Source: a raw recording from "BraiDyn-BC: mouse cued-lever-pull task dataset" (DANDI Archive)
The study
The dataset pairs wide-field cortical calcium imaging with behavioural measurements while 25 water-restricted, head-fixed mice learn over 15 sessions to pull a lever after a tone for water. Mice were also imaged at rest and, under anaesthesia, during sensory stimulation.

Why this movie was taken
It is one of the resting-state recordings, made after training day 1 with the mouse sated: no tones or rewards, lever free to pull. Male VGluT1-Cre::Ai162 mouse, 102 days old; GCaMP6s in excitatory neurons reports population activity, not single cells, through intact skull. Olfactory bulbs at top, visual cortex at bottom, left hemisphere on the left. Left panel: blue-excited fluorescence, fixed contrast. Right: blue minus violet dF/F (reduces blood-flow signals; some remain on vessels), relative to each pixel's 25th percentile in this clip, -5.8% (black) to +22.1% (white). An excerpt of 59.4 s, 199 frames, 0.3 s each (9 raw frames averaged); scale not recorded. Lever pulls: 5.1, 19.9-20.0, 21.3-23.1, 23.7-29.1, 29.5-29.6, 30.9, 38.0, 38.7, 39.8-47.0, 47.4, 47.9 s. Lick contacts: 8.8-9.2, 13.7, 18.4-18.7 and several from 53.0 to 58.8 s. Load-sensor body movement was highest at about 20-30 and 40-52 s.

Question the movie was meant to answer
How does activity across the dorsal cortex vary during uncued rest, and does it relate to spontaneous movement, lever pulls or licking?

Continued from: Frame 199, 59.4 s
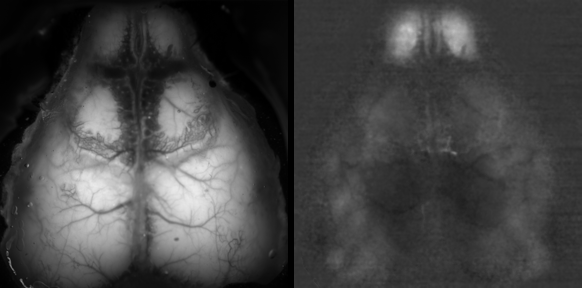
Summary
The excitatory neurons of the mouse's dorsal cortex work as regional networks, usually paired across the hemispheres, probably by callosal, thalamic and neuromodulatory connections. GCaMP6s reports their summed calcium entry and stretches brief bursts over about a second.

Early on, while body movement is mostly low, the cortex alternates between states: a visual burst (1.2-1.5 s), frontal activity with intermittent midline strips (6-8 s), broad activation around a lick with movement (9.0 s), then bilateral troughs (11.4 and 14.4 s). Frontal and midline areas lead the recovery, and activity becomes broad around the 18.4 s lick, again with movement.

From 19.2 s a medial parietal-somatosensory band strengthens. Medial, probably hindlimb and trunk, somatosensory cortex then stays active through both long pulls and about a second beyond them (to 30.0 and 48.0 s), as postural and limb feedback would predict. Visual cortex surges with the first long pull and just before the second, then fades. It bursts again at 48.3-52.5 s, without a long pull but with much body movement, and during licking (54-58.8 s), while medial areas fall low. The olfactory bulbs rise and fall with movement over the minute but keep their own faster timing.

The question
Partly answered. Activity varies by region rather than as one global level. Body movement shows the clearest relation: over 2 s averages it correlates at about 0.9 with medial somatosensory and parietal cortex, 0.6-0.7 with visual cortex, 0.75-0.8 with the bulbs and about -0.1 with anterolateral frontal cortex. Clips from two other resting mice show the same ordering between medial somatosensory and anterolateral frontal cortex. Pulls follow movement and relate less closely (about 0.8 medially). Brief pulls are inconsistent: those at 5.1 and 30.9 s bring no comparable surge, and the band at 19.2 s precedes its pull. Licks come with broad activation when the body moves too (9.0 and 18.6 s), but not at 13.7 s, when it does not, nor at 53.4 s, when movement is falling. The visual burst at 1.2 s and frontal pulses at 14.7 s need no pull, lick or movement increase. The link is also incomplete, as medial activity drops at 48.3 s while movement is high. One minute, few events, unmeasured face and eye movement, and residual blood signal prevent causal conclusions.

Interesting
1. During the first 18 s, visual and anterolateral frontal areas oppose each other once the activity common to the whole cortex is removed (correlation about -0.85), but not afterwards (about 0.1). Competing network states could hold only while the mouse is still. Confidence is moderate, from one short quiet period. Test: compare still and moving periods across many sessions with pupil and face video, then silence one area.

2. The two olfactory bulbs track each other closely until 48.6 s (correlation 0.98). Then the left collapses to near baseline at 49.8 s while the right stays bright, and the right dims later, by 51.6 s. Unequal nostril airflow could reduce input on one side at a time. I am confident of the asymmetry but not of its cause. Test: record airflow from each nostril and block one.

3. Visual bursts change their dominant hemisphere, right at 48.6 s (about 19% against 12%) and left at 54.9 s (about 9% against 4%), so shared arousal alone is unlikely. Uneven visual input or eye movement could explain it. Confidence in the cause is low. Test: track both eyes, and repeat in darkness with a calcium-insensitive reporter as a blood-signal control.

